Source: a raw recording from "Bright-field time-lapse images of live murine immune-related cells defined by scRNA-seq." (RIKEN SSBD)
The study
Single live mouse cells were filmed in bright field, then isolated by an automated cell picker and profiled by single-cell RNA sequencing, which gave each cell its type. One set covers three cell lines (T cell, leukemia, hematopoietic progenitor); the other covers primary CD4+ T, CD8+ T and B cells from blood.

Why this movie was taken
It is one of many recordings pairing a live cell's appearance over time with its sequenced type; it was not chosen for a particular event. This cell was typed as T cell line; the three lines were imaged as a mixture (inferred from the file name). Nikon Ti2-E inverted microscope, 20x objective, one focal plane, 30 frames, 1 min apart, 0 to 29 min. There is no fluorescent marker: grey level is optical contrast and depends on focus. The field is a 32 x 32 µm crop, enlarged 4x to 0.08 µm per pixel, so fine detail is limited. Contrast is fixed; no frames were dropped or averaged. The crop appears re-centred on the cell in each frame (inferred), so travel across the dish cannot be read. No treatment is recorded; medium, temperature and substrate are unknown.

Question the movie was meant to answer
What do the outline, size and internal texture of a single live cell of this line look like over 29 min, and do they change?

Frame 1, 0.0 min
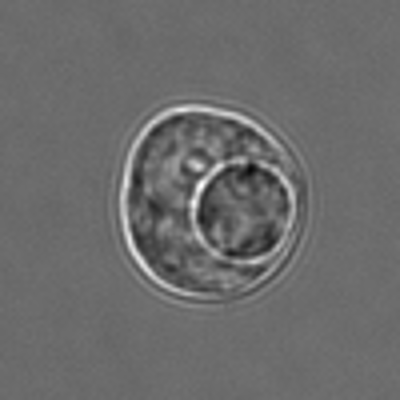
The system is one live mouse T cell line cell: a membrane over an actin-myosin cortex, enclosing cytoplasm, organelles and a nucleus. In lymphoid cells generally, cortical tension rounds the cell, while actin assembly and local weakening of the cortex produce protrusions or blebs. Proliferating lines tend to be larger than resting blood T cells. With no stimulus recorded, the movie probes baseline behaviour: whether outline, size and internal organisation hold over 29 minutes, later matched to the cell's transcriptome.

The cell is now about 15 µm across, smooth and without visible blebs or protrusions. Its continuous border and mottled cytoplasm fit an intact membrane, though they don't prove viability. A refractile granule of about 1 µm, perhaps a lipid droplet or vesicle, lies beside its most unusual feature: an off-centre, almost perfectly round body about 8 µm wide, pressed toward one side.

This body's sharp rim, bright outside and dark inside like the cell's own border, suggests a body denser than the surrounding cytoplasm, such as an engulfed or overlapping smaller cell. A large vacuole, a bleb seen face-on or an unusually distinct nucleus remain possible, because one focal plane cannot separate inside from above or below, and rim contrast depends on focus.

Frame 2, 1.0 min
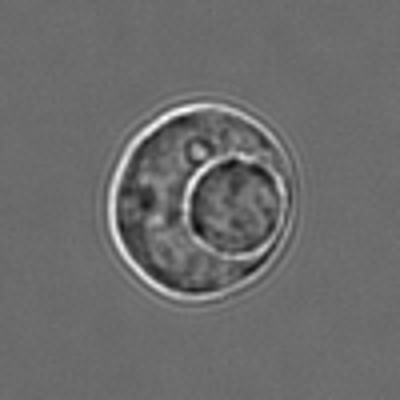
The cell has smoothed its outline within a minute rather than rounding up overall. The flattened flanks seen at the start have largely filled into an even oval, but the cell is still about 9% longer than wide; its width stays near 15 µm, so it was reshaped without obvious swelling. A contractile actin-myosin cortex evening out its tension would probably do this, although a slight roll of the cell could also present a smoother profile.

The large round body keeps its 8 µm diameter and its place near one side of the border, so it travels with the cell. That makes a chance overlap with a loose neighbour somewhat less likely, but does not exclude an attached cell or show that the body is inside.

The refractile granule has shifted about 1 µm along the body's rim, in a sense that simple in-plane rotation of the whole cell does not explain. Motor-driven transport, cytoplasmic jostling or a roll in depth could move it. The mottling has also rearranged, probably through organelle movement, with focus contributing.

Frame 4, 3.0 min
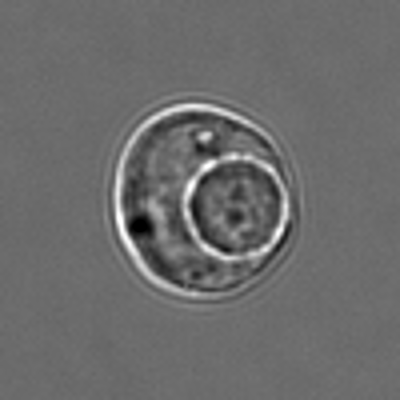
The cell's outline is fluctuating rather than settling. The flank beside the large body is already flat again by 2 min, leaving the cell about 12% longer than wide, and it stays flattened at 3 min while the width narrows by a few tenths of a micrometre; the smoothing seen at 1 min was therefore temporary. Uneven, changing cortical actin-myosin tension is a likely cause, though rolling could contribute.

The large body stays circular and about 8 µm wide while the cell deforms, so it is probably stiffer or under higher tension than its surroundings. The outline flattens on either side of it, as if the cell surface were draped over it; this favours an enclosed or firmly attached body but doesn't prove it. Its mottled interior, with small dark spots, makes an empty vacuole less likely, but cannot distinguish a nucleus from a smaller cell.

The refractile granule moves roughly another micrometre, now away from the body toward the outer border. A very dark granule stands out near the opposite border. It may be the fainter spot seen there earlier, shifted in depth as the cytoplasm stirs, rather than newly formed.

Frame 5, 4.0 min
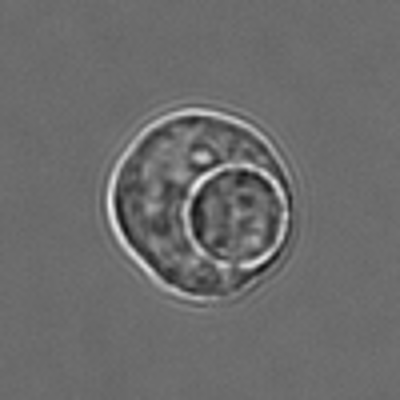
The cell keeps reshaping while holding its bulk. Its side opposite the large body pushes out by about half a micrometre into a blunt corner between two straighter flanks, and the border dips slightly beside the body. Uneven cortical tension, redistributing cytoplasm without much volume change, would probably produce this; no discrete bleb appears.

The large body again stays circular and about 8 µm wide as the outline around it changes, supporting a stiff or tense structure. Its internal dark spots have rearranged within a minute. That fits mobile contents or a rotating body better than fixed nuclear landmarks, but focus or cytoplasm lying above or below could also alter the pattern. A small break in its rim is too brief to call an opening.

The refractile granule moves back inward by about a micrometre, so its earlier approach to the border was not sustained transport. The very dark granule is no longer visible, most likely because it left the focal plane, though dispersal cannot be excluded.

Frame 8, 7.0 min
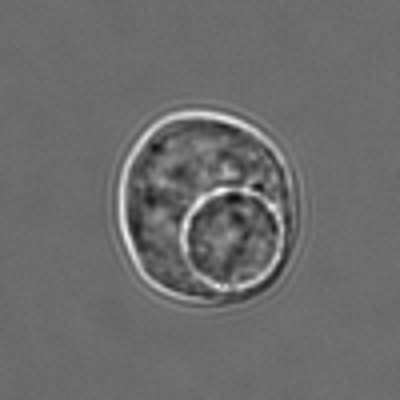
The cell has repositioned the large body while reshaping around it. The body travels roughly 2 µm along the inside of the outline, gradually at first and most clearly between 6 and 7 min, while staying circular and about 8 µm wide. As it arrives, the dented flank there rounds out, and a strip of cytoplasm about 1 µm thick appears by 6 min between the body and the border it had been pressing against. This favours a stiff, mobile body inside the cell, although rolling of an attached one could look similar.

The blunt corner from 4 min has retracted, and in the last minute the cell narrows by almost 1 µm without shortening. Cortical contraction pushing cytoplasm and body aside would probably do this; a roll could contribute.

The refractile granule dims and appears to shift in the same sense, but not in step with the body, so simple in-plane rotation is insufficient. Very dark granules have reappeared, supporting movement in and out of focus rather than dispersal.

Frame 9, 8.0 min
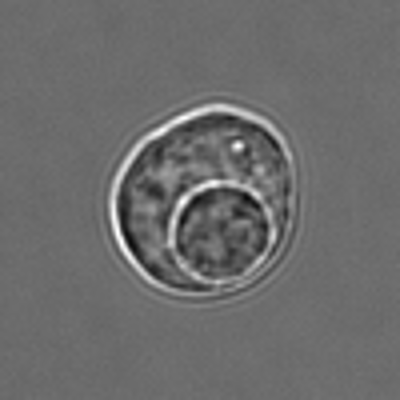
The cell swings its long axis round by roughly 40° within a minute, undoing part of the narrowing just seen: the side that had drawn in fills out again by about half a micrometre. Its flank away from the large body bulges outward, while a neighbouring flank flattens and dips slightly beside a new blunt corner on the side opposite the body. This fits contraction in one patch of cortex pushing cytoplasm toward a more relaxed patch. Rolling could contribute, but in-plane rotation of the whole cell does not explain it, because the body turns only about 10° around the cell's centre; no discrete bleb forms.

The body shifts roughly half a micrometre back toward the cell's midline. More cytoplasm now separates it from one flank, while the strip beside the next stretch of border thins and the body's rim looks straighter. Pressure against the cortex might slightly flatten it, but overlapping rims could mimic this. Its diameter stays near 8 µm and its internal pattern changes again.

A refractile granule is bright again, about 2 µm farther from the body than the dim one at 7 min. If it is the same granule, it has moved outward and back into focus. The very dark granules fade, again suggesting movement in depth.

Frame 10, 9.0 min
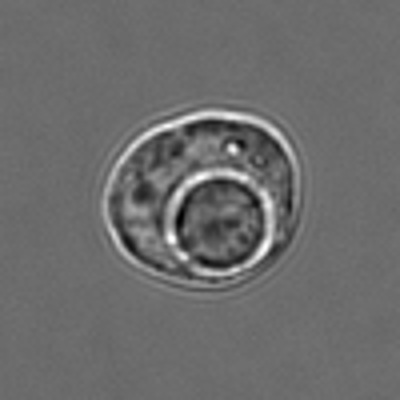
The cell squashes along the axis through the large body and spreads sideways, shortening by about 1 µm and widening by nearly as much. Its blunt corner opposite the body is softened, while its flank away from the body bulges farther, carrying a dark cytoplasmic patch outward with it. Cortical contraction at the two ends, pushing cytoplasm toward the sides, would probably do this; rolling or a height change could contribute.

The body moves almost 1 µm inward from the nearest border, and the edge that looked straight at 8 min is round again. It therefore recovered from slight compression or was never deformed, its rim merely overlapping the border. A wider strip of cytoplasm now lies beside that edge, further favouring a body inside the cell. Its rim brightens and thickens while nearby cell border dims, suggesting the body also shifted in depth; that could explain its changed interior pattern and a small break in the rim.

The refractile granule shifts only about half a micrometre, so the cytoplasm around it is not swept along with the body.

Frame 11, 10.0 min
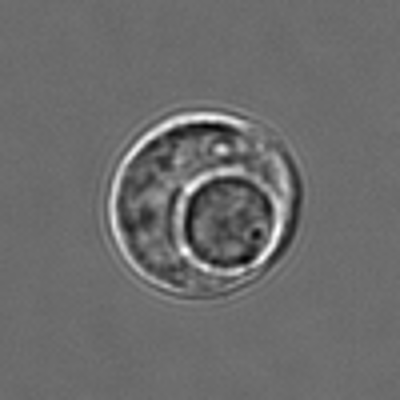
The cell rounds up again, undoing much of last minute's squash: it lengthens by about half a micrometre along the shortened axis while its width barely changes, and its bulging flank smooths out. A more even cortical tension would probably do this.

The contents also turn together. The large body, the refractile granule and the dark cytoplasmic patches all shift around the cell's centre in the same sense, by roughly 10-20°, if the patches are the same ones. Unlike in earlier intervals, whole-cell rotation explains most of the movement, so the body's shift here is not evidence that it moves independently inside.

The flank nearest the body loses its bright border and shows a dark band outside a fainter inner line. Because the outline hardly extends there, a tilt out of focus seems likelier than a shallow bleb. A dark spot in the body sharpens as it travels with it, so it probably belongs to the body, though a granule above or below remains possible.

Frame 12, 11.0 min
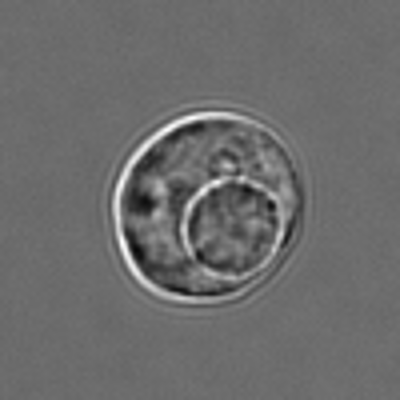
The cell loses the near-circular outline of a minute ago while keeping its bulk. The flank outside the large body flattens and dips slightly, the flank opposite straightens, and the border between them fills out by under half a micrometre. Uneven cortical tension redistributing cytoplasm would probably do this.

The contents no longer turn together. The body hardly moves relative to the cell and stays about 8 µm wide, but the refractile granule moves roughly 1 µm inward to its rim, and a dark cytoplasmic patch darkens and shifts about as far along the opposite side. Cytoplasmic stirring explains this better than another in-plane rotation.

Much of the border's dark band has gone, supporting a passing focus or tilt effect over a bleb. The body's thinner rim and new interior mottling also suggest altered focus. Its dark spot is gone from its former place; a similar one now lies about 2–3 µm away at the rim. If it is the same spot, the body's contents moved or the body turned; a different spot entering focus is equally possible.

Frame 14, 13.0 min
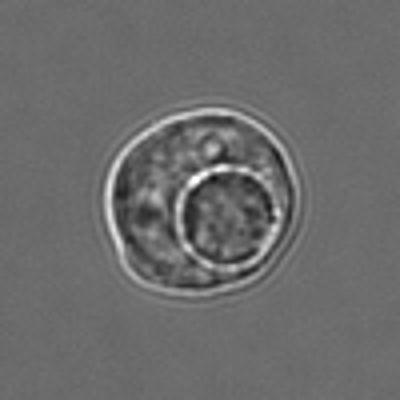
The cell keeps deforming locally without obvious net swelling. By 12 min the flank opposite the large body draws in and dips slightly while the neighbouring border bulges. By 13 min that dip has eased and a small notch appears farther along, setting off a broad, shallow lobe that extends only a few tenths of a micrometre. Shifting patches of cortical contraction would probably do this. A dark arc runs inside the lobe, but one frame cannot show whether it is old cortex beneath a bleb or simply organelles.

The contents move together at first: body, refractile granule and dark patch all shift in the same sense by 12 min, but by about 12°, 13° and 27°, so stirring probably adds to rotation. The turn then stops. The patch drifts partly back and fades, while the granule moves almost 1 µm outward from the body.

The body stays round at about 8 µm. Its interior pattern changes again, so the dark spot cannot be followed reliably. The nearby cell border is distinct again, strengthening the tilt or focus explanation for its earlier dark band.

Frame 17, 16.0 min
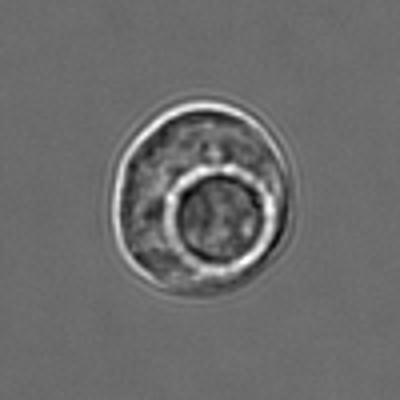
The cell absorbs the shallow lobe seen at 13 min and is nearly round by 14 min, so that lobe was passing cortical unevenness rather than a growing bleb. The roundness does not last: at 15 min the cell is drawn out by roughly a tenth, with a slight dip in the flank near the refractile granule, and in the final minute it narrows by roughly 0.5-1 µm without getting longer. Its projected area falls by about 5-8%; contraction that thickens the cell in depth, or a roll, explains this better than volume loss, and the border beside the large body again shows a dark band.

The body shifts about half a micrometre toward the cell's midline and stays round. Its thicker rim suggests a change in depth, not growth. A dark spot appears within its outline at 14 min, lies about 1 µm farther inward at 15 min with a bright halo, then vanishes. A granule moving inside the body, or in cytoplasm above or below it, would fit.

The refractile granule moves about 1.5 µm along the body's rim by 15 min while the body hardly moves; a dimmer granule then lies near the starting place. Dark granules gather near the opposite border and fade. This supports stirring in depth over whole-cell rotation alone.

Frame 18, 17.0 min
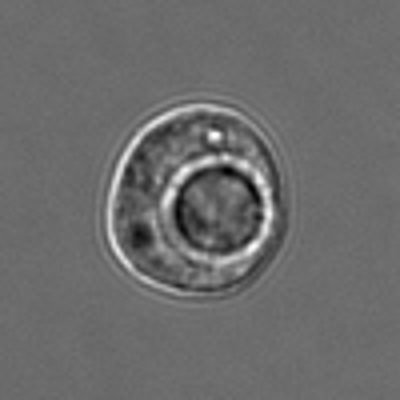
The cell's contents turn part-way around while its bulk holds. The large body shifts almost 1 µm along the nearby border, and a dark cytoplasmic patch on the opposite side moves the opposite way and darkens; if it is the same patch, both turn about 20° in the same sense. Whole-cell rotation or internal flow along the cortex could do this. The widest part of the flank opposite the body moves around in the same sense, favouring rotation, although uneven cortical tension could also reshape it.

The refractile granule doesn't follow that turn. It brightens and moves about 1.4 µm outward from the body, so cytoplasmic stirring or transport probably adds to the rotation, with movement in depth restoring its brightness.

The body stays round at about 8 µm and is now separated from one stretch of border by a wider cytoplasmic strip. A faint second arc follows its rim on the side facing the dark patch. A surrounding vacuole membrane, as around an engulfed cell, could produce it, but so could a focus fringe from tilting.

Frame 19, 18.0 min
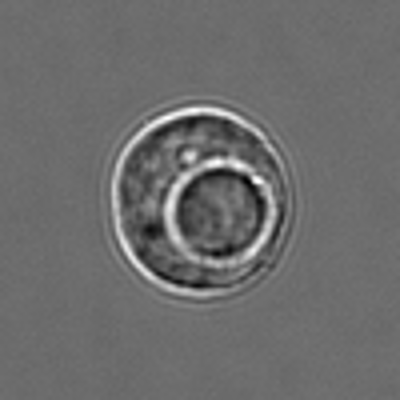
The cell rounds up again without obvious swelling: the flank opposite the large body, straight a minute ago on one side of its widest part, fills out into a nearly circular curve. A more even cortical tension would probably do this, although a roll could add to it.

The turn seen at 17 min does not continue. The large body stays within about half a micrometre of its place, and the dark patch shrinks and shifts about half a micrometre inward without going farther around. The refractile granule, if it is the same one, dims and moves about 2.5 µm to the body's rim. That is a large step while its surroundings hold still, so transport or local stirring explains it better than whole-cell rotation. A second bright spot on the body's rim may be another granule entering focus.

The faint second arc is gone, leaving one clean rim, which weakens the vacuole-membrane reading and favours a tilt fringe. Part of the nearby border is bright again, while the next stretch shows a broken double edge, so tilt probably persists there.

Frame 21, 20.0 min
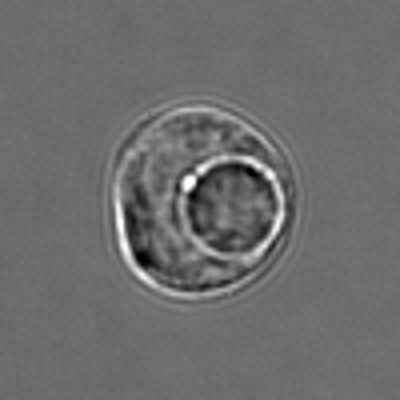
The cell turns its contents and then presses the large body against the border. In the first minute, the body and the dark cytoplasmic patch both shift around the cell's centre by about 15°; the refractile granule goes the same way but farther, about 2 µm, ending on the body's rim. Whole-cell rotation plus local transport or stirring would probably do this.

The turn then nearly stops. The body shifts another half micrometre outward and the bright granule moves with it, suggesting temporary attachment or simply shared flow. The body's outer edge becomes slightly angular, so contact may be deforming it, although overlapping rims could look the same.

The outline flattens beside the body, while the flank by the dark patch straightens and then bulges. Uneven cortical tension is likely. The opposite border gains a dark outer band, probably from tilt, though a shallow bleb is possible. A faint arc beside the body's rim returns as that rim thins, again fitting a focus fringe better than a vacuole membrane.

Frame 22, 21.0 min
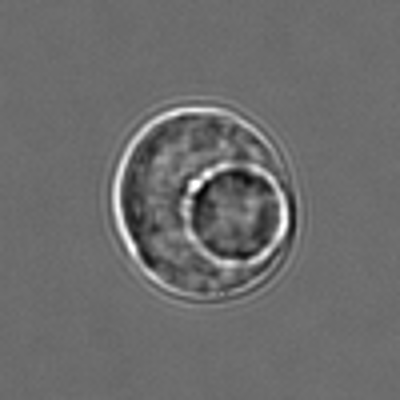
The cell presses the large body harder against its border while its opposite side rounds up. The body shifts about 0.7 µm outward and around the border, until their rims nearly merge. A dark crescent outside the contact and a slight shoulder in the outline fit cell surface stretched over a stiff body, though a focus fringe could exaggerate both. The body's contact edge is still slightly angular, but its diameter stays near 8 µm.

The flank that bulged beside the dark cytoplasmic patch draws in by about half a micrometre. Cortical contraction there could push contents toward the body's side; a roll could add to it.

The refractile granule and its smaller companion keep their spacing and turn roughly 10° around the cell's centre with the body, supporting continued attachment or shared flow. The dark patch fades without following, so organelles there probably disperse or leave focus. The border's dark band gives way to a clean edge in nearly the same place, favouring tilt over a bleb.

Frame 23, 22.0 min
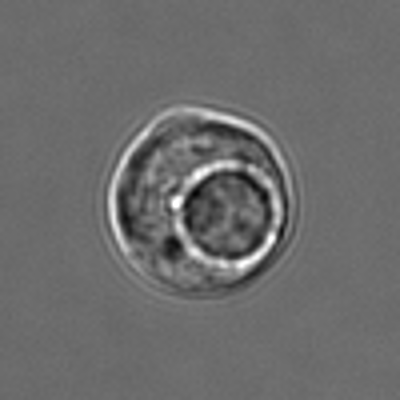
The cell eases its contact with the large body while its cortex deforms elsewhere. The body moves inward by at most a few tenths of a micrometre and stays close to the border, but its angular contact edge and the shoulder in the outline disappear. Either contact flattened it slightly and it recovered, or overlapping rims had exaggerated the angle. Its thicker rim suggests some movement in depth, which could by itself change how the contact looks.

One flank opposite the body flattens and dips slightly beside a new blunt corner, while the next flank fills out by about half a micrometre. Contraction in one cortical patch probably pushes cytoplasm toward its neighbour. Pale, organelle-poor cytoplasm under the corner could mark an early bleb, but one frame cannot show that. The border dims on the far side, so a roll probably contributes.

The refractile granule moves about 2 µm along the body's rim, away from the likely companion, which weakens the firm-attachment reading at 21 min and favours local stirring or transport. A dark spot about 1.5 µm wide appears beside the body, probably organelles entering focus.

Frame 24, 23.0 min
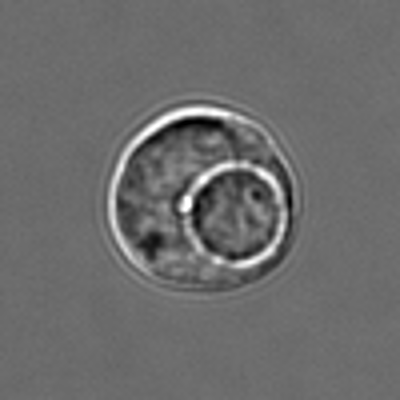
The cell smooths out last minute's corner without obvious swelling: the dipped flank beside it fills into an even curve, probably as cortical tension evens out. A thick dark band replaces the pale cytoplasm under the corner, so the early-bleb reading at 22 min now looks unlikely; a change in focus there could contribute.

On the next flank, toward the large body, the border thins and a dark line curves inward from it to the body's rim, enclosing a pale pocket of cytoplasm. This could be old cortex beneath a shallow bleb, but the outline hardly bulges, so organelles or a tilted cell edge are at least as likely.

The body shifts about half a micrometre back toward the border, and the refractile granule stays on its rim, moving with it. The dark spot, if the same one, becomes irregular and moves about 1.5 µm the other way, so local stirring explains this better than uniform flow. A haloed dark spot within the body's outline probably reflects contents coming into focus.

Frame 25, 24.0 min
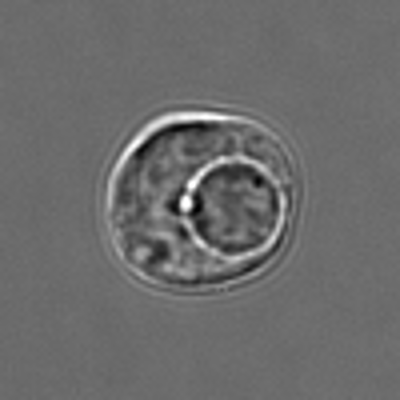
The cell contracts across one axis, shortening by about half a micrometre while widening only slightly. The flank carrying the thick dark band flattens, and its neighbour toward the large body rounds outward. Uneven cortical tension probably moves cytoplasm between them; the dimmer border near the body suggests that tilt contributes.

The dark line across that neighbouring flank breaks up into ordinary mottling and leaves no bulge. This weakens the old-cortex reading from 23 min and favours organelles or a passing focus effect.

The body shifts about half a micrometre toward the flattening axis's dark-band side. It stays near 8 µm across, but its rim thins and straightens slightly on the cytoplasmic side, through mild deformation or a focus change. The dark spot within its outline sharpens and moves almost 1 µm, farther than the body, so it is probably mobile, inside the body or above or below it.

The refractile granule brightens but stays put as the body slides past, further weakening firm attachment. The dark cytoplasmic spot shifts nearly 1 µm the other way, so local stirring continues.

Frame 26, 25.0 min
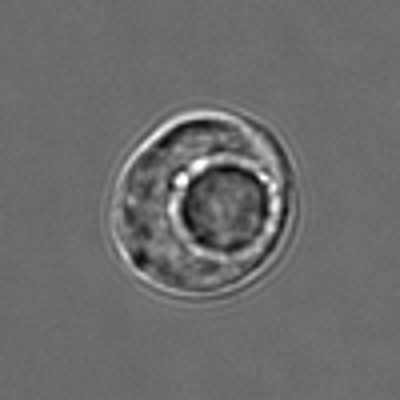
The cell reverses last minute's contraction, narrowing by about half a micrometre and lengthening by a similar amount. One flank opposite the large body straightens beside a blunt corner. Uneven cortical tension redistributing cytoplasm would probably do this, with little sign of swelling.

The body moves almost 1 µm inward from the border and loses the slight straightening of its rim, so that was brief deformation or a focus effect. Its diameter stays near 8 µm, but its rim thickens and its internal dark spot vanishes, suggesting movement in depth. Several bright beads along the rim may be small granules around the body or focus-sharpened edge.

The refractile granule and its likely companion travel 1.5–2 µm around the rim in the same sense, roughly 30° about the body's centre. The body may have turned with them attached, reopening the attachment reading doubted at 24 min, though shared flow would also fit. A dark band outside a bright inner line returns at the neighbouring border without much bulging, favouring tilt over a bleb.

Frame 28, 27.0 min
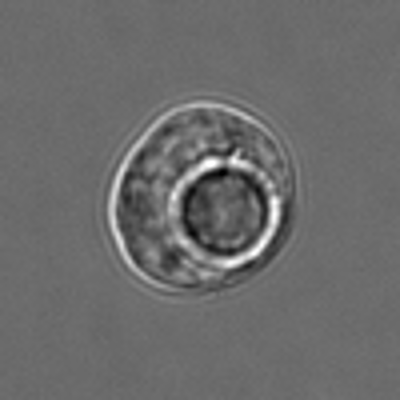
The cell redistributes cytoplasm around the large body without obvious swelling. Between 26 and 27 min its side on the granule-bearing face of the body extends by about half a micrometre, while the adjoining flank straightens and dips slightly and the border next to the body flattens. Uneven cortical tension would probably do this. The body stays round, near 8 µm, but shifts about half a micrometre relative to the outline, toward the flattened border.

Granules on the body's rim now converge: one advances about 20° per minute, while a bead from the other side comes to meet it at a similar pace, if identities hold. That counts against the 25 min idea that they turn with an attached body, and favours local flow or transport.

Near the opposite border a granule turns sharply dark at 26 min, then only a weaker spot remains about 2 µm inward, fitting movement in depth. The border's dark band clears and reappears farther round beside the body, so tilt probably continues.

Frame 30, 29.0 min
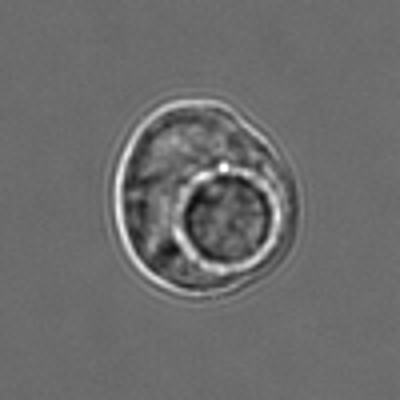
The cell squeezes, then buckles locally, without obvious swelling. By 28 min it narrows by about 1 µm and lengthens slightly. By 29 min it regains about half that width while the flank on the granule-bearing side of the large body dips inward, leaving a blunt lobe beside a shoulder over the body. Uneven cortical contraction, with the surface partly draped over a stiff body, would probably do this; a roll could contribute.

A granule with a dark halo lies over 1 µm off the body's rim at 28 min, then a compact bright one sits on it. If they are the same, it moved in depth and inward, farther than the body's half-micrometre shift. A very dark granule near the opposite border likewise gives way to a weaker spot about 2 µm inward. A dark patch inside the body's outline travels with it, so it may belong to the body.

Over 29 minutes, the cell stayed near 15 µm across, with restless cortex and cytoplasm but no division or lysis. The body stayed round, near 8 µm; its mobility favours an internal or attached structure, but its identity remains unresolved.

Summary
This T cell line cell behaves as a fluctuating cortical shell around moving cytoplasm and one large, round, off-centre body. The outline reshapes every minute or so by about 0.5–1 µm, then recovers: it smooths at 1 min, flattens beside the body at 2–3, narrows at 7, swings its long axis at 8, squashes at 9, rounds at 10, loses a shallow lobe by 14, smooths a corner by 23 and dips inward at 29. Shifting actin-myosin tension probably drives this, with rolling contributing.

The body stays near 8 µm and nearly round. It moves about 2 µm by 7 min, turns with other contents at 10, 12 and 19 min, lies against the border at 20–21 and eases back slightly at 22, yet remains on the same side. Granules often move differently from it, as at 11, 18 and 26–27 min, so stirring or transport adds to rotation. The body is probably stiff or tense, and internal or firmly attached. No division, lysis or clear bleb growth is seen.

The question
The cell is rounded, about 15 µm across, with a continuous border, mottled cytoplasm and an 8 µm body. Its outline changes repeatedly but reversibly: compare the flattened flank at 0 min, blunt corners at 8 and 22, the rounder outlines at 10 and 18 and the dipped flank at 29. Projected area averages within about 3% between the first and last ten minutes, no more than it varies from frame to frame, so there is no clear net swelling or shrinkage; brief width changes reach about 1 µm. Texture rearranges throughout, while the body persists.

The movie answers clearly for outline and projected size, but only partly for texture. One focal plane cannot give volume or separate moving organelles from changing focus, and one cell cannot represent its line: three other cells of this line filmed the same way show no comparable body, though their focus differs.

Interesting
1. The body could be an engulfed or attached cell. If both are spheres, it holds only about 15% of the cell's volume, small for a proliferating T cell's nucleus; a vacuole or unusual nucleus remains possible. A wrapping vacuole, reported as a hallmark of early cell-in-cell structures (PMC3824662), is not resolved here. Confidence is low to moderate. Confocal stacks with membrane and DNA dyes would test this. Mixed-line transcripts in this cell's sequencing would support a captured partner from another line, but same-line engulfment could escape detection.

2. The body's rim is thin for the first 8 min, then up to about 40% thicker at 9–10, 14, 16–19, 22 and 25–29 min, thinning again at 11–13, 20 and 24, while the cell border keeps its width. The rim tends to be thick when the body lies nearer the cell's centre in projection and thin when it lies out at the side. That fits a body carried up or down along the inside of a rounded cell, or with a rolling one, better than a change in its density such as degradation, which should not reverse within a minute. Confidence is moderate; timed focal stacks would test depth, and an acidity dye would test for degradation.

3. Granules move along the body's rim, and two converge at 27 min, suggesting tracks or local flow around it. Confidence is low because identities are uncertain at one-minute spacing. Faster imaging with labelled lysosomes and microtubules, with and without nocodazole, would test transport.

